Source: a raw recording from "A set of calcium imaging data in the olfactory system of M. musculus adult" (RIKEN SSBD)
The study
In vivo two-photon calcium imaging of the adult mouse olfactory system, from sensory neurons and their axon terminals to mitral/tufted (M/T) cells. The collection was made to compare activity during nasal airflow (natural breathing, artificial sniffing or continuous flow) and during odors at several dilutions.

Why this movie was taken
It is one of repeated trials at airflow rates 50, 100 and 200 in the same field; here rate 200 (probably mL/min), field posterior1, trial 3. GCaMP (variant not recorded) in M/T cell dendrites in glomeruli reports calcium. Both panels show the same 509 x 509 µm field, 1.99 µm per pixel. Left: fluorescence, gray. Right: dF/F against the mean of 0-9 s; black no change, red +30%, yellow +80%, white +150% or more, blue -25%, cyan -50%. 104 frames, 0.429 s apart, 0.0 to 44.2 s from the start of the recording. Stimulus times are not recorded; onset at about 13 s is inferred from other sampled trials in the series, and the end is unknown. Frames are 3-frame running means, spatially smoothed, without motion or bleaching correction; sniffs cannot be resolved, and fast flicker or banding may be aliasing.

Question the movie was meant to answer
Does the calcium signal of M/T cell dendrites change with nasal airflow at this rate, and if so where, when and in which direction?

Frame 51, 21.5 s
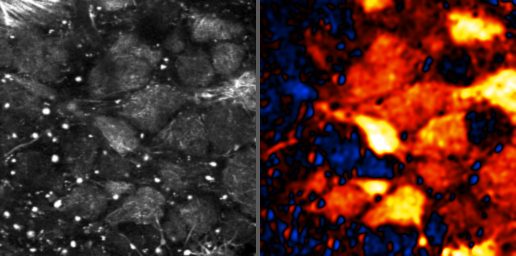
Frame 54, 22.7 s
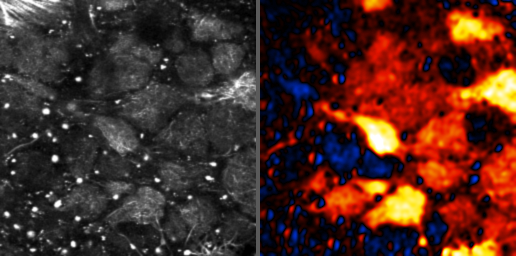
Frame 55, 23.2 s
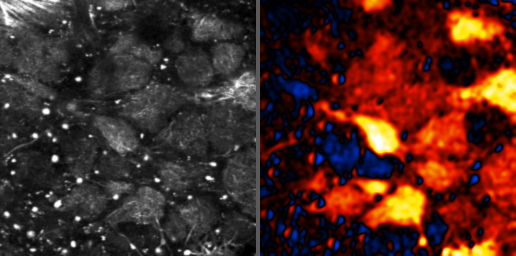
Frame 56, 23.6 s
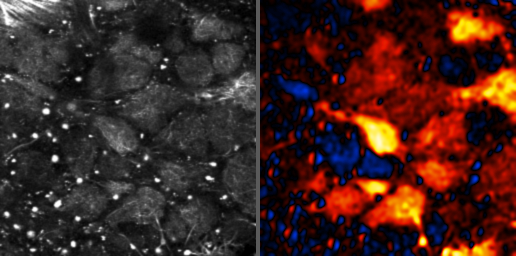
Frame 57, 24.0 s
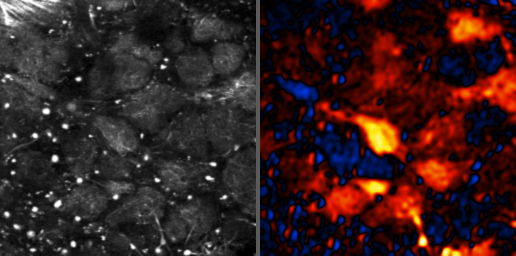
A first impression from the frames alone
One glomerulus regains calcium before the general collapse and does not switch off with it. Seen: this glomerulus falls from its early peak to about 30% by 21.5 s, climbs to about 40-43% at 22.7-23.2 s, and keeps that gain through 24.0-24.5 s while the glomerulus directly above it drops to near baseline. Known: slow indicator decay cannot produce a rise. The fast falls next to it also show that the indicator can report a quick offset. Inference: its drive had separated from the shared flow drive before the flow apparently ended. Because the rise starts before the collapse, release from inhibition at offset cannot start it. A different receptor input, recurrent external tufted-cell activity or gradual loss of inhibition could.

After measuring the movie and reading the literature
One smell-bulb glomerulus stays active after airflow stops
When the air flow through a mouse's nose apparently ends, most strongly driven glomeruli in one field fall silent within seconds, but one small glomerulus keeps an irregular calcium signal for 10-20 seconds in 4 of 4 fast-flow trials; the small rise just before the stop is real but cannot be told apart from that glomerulus's ordinary fluctuations.

What cannot be tested comes first: the movies carry no flow record, no receptor terminals and no unaveraged frames, so cause is untested and the flow end is inferred from the collapse.

The glomerulus under the teardrop tuft does what the first reader described. It goes from 32% at 21.5 s to 45% at 23.2 s and is still 35% at 24.5 s, while the glomerulus above drops from 50% to 5%. The gray panel agrees. Drift is below half a pixel, and the two halves of the glomerulus move together.

The first inference, that the regain shows its drive parting from the flow before the stop, is not established. The rise appears in 3 of 4 rate-200 trials and reverses in the fourth, where the glomerulus rises again only after the collapse. A circular-shift test gives p = 0.057 on all four trials and 0.18 without the one in which it was noticed. In trial 3, 22 of 290 active tiles rose more. After offset, the same glomerulus rises by more than its pre-offset rise in 3 of 4 trials. Against my reading, the glomerulus above fell in 3 of 4 trials while the target rose in 3, so the wobble is not merely shared. Four trials leave the question partly open.

The second part, that it does not switch off, is solid. In 4 of 4 rate-200 trials it holds 0.38-0.57 at 26-30 s and decays with tau 14-25 s, against 0.3-4.0 s in five other driven glomeruli. At 31-36 s none of 183 other late-driven tiles exceeds it in any of these trials; at 26-30 s 6 of 183 do in trial 1. The tail is weak at rate 100 and absent at rate 50, one trial each. Running averages can shift events by about a frame and sniffs may alias, but neither makes a tail this long, and neighbours show the indicator can fall fast.

The first reader excluded release from inhibition because the rise precedes offset. That argument weakens once the rise is not tied to offset. A suppressed glomerulus nearby climbs after flow to the target's late level, so rebound may feed the late tail, though not the larger early part. Trace odour, slow receptor recovery and recurrent bursting remain open.

The nearest opened paper, PMC13066794, shows M/T dendritic activity lasting 10-15 s or more after odours. What is left as new is a single glomerulus doing so after intended airflow alone. Iwata et al. 2017, the probable source, could not be read.

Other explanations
1. First reader's version, drive separates from flow drive just before offset: about 20%. For: rise in 3 of 4 trials, peak at 23.2 s in those 3, glomerulus above falling in 3 of 4. Against: trial 1 goes down, p = 0.18 without the discovery trial, equal or larger rises after offset.
2. Post-flow rebound or release from inhibition feeding the tail: about 35%, can coexist. For: undriven or suppressed glomeruli climb after flow (suppressed-left -0.12 to -0.18 during flow, then 0.15-0.25 at 38-44 s, the target's own late level; upper-left -0.02 to -0.06, then 0.12-0.17 at 26-30 s; rate 200). Against: the 0.38-0.57 level right after offset is well above these.
3. Trace odour or slow receptor recovery as the source: about 35%, untested.
4. Recurrent external tufted or M/T bursting: about 30%, untested.
5. Slow indicator decay: under 5%. Neighbours fall with tau 0.3-0.7 s and the target rises again after offset.
6. Motion, focus or spill-over: under 5%.
7. Averaging and aliasing: the 3-frame mean (1.3 s) smooths and can shift the rise or collapse by about a frame, and aliased sniffs could produce the wobble during flow. Neither can make a 10-20 s tail.

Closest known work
Nearest, PMC13066794 (opened, passages): two-photon GCaMP6f imaging of mouse M/T glomerular dendrites; odour-specific activity lasts 10-15 s or longer after odour offset, with OFF patterns anticorrelated with ON. Same: signal, compartment, persistence. Differs: odour, not airflow; emphasis on inverted patterns, whereas this glomerulus continues in the same direction. Left as new: one example after intended airflow alone.
PMC8059884 (opened, passages): glomerulus-specific prolonged glutamate increases onto M/T dendrites that return slowly to baseline after odorant offset; odour, input signal. It cites Matsumoto 2009 (persistent mitral discharge) and Patterson 2013 (afterimage), not read; PMC3761593 is not in the open collection.
PMC3027679 (opened, passages): airflow entrains a population of rat M/T cells; passages read do not mention outlasting activity.
PMC6597857 (opened, passages): clean-air inhalation drives 22/231 superficial tufted and 0/89 mitral cells; notes incomplete odour clearance after stimulation.
PMC13116878 (opened, passages): airflow-dependent glomerulus-specific basal activity.
PMC4254087 (abstract only): prolonged mitral bursts in anaesthetised rat.

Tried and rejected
Rejected as causes: motion (at most 0.4 px within the trial), saturation (0.28% of pixels), spill-over and partial-glomerulus artefacts, colour-scale misreading (both panels agree). Narrowed: my first view that the rise is a wobble shared with neighbours, because the glomerulus above fell in 3 of 4 trials; and that the target is always the brightest after offset, because 6 of 183 tiles beat it at 26-30 s in trial 1 and the teardrop's mean there is 0.50 against 0.38. The target is not exceptional at rate 50, and at rate 100 the excess appears only at 31-36 s (0 of 183 above it, against 9 of 183 at 26-30 s). By ratio of post-flow to late-flow signal, a tile at the left (x48, y168: 0.87) is also slow, near the rebound glomeruli. Cross-trial timing in late flow is inconsistent (pairwise r -0.11 to 0.78). Not testable: valve time, raw frames, receptor terminals, odour content.

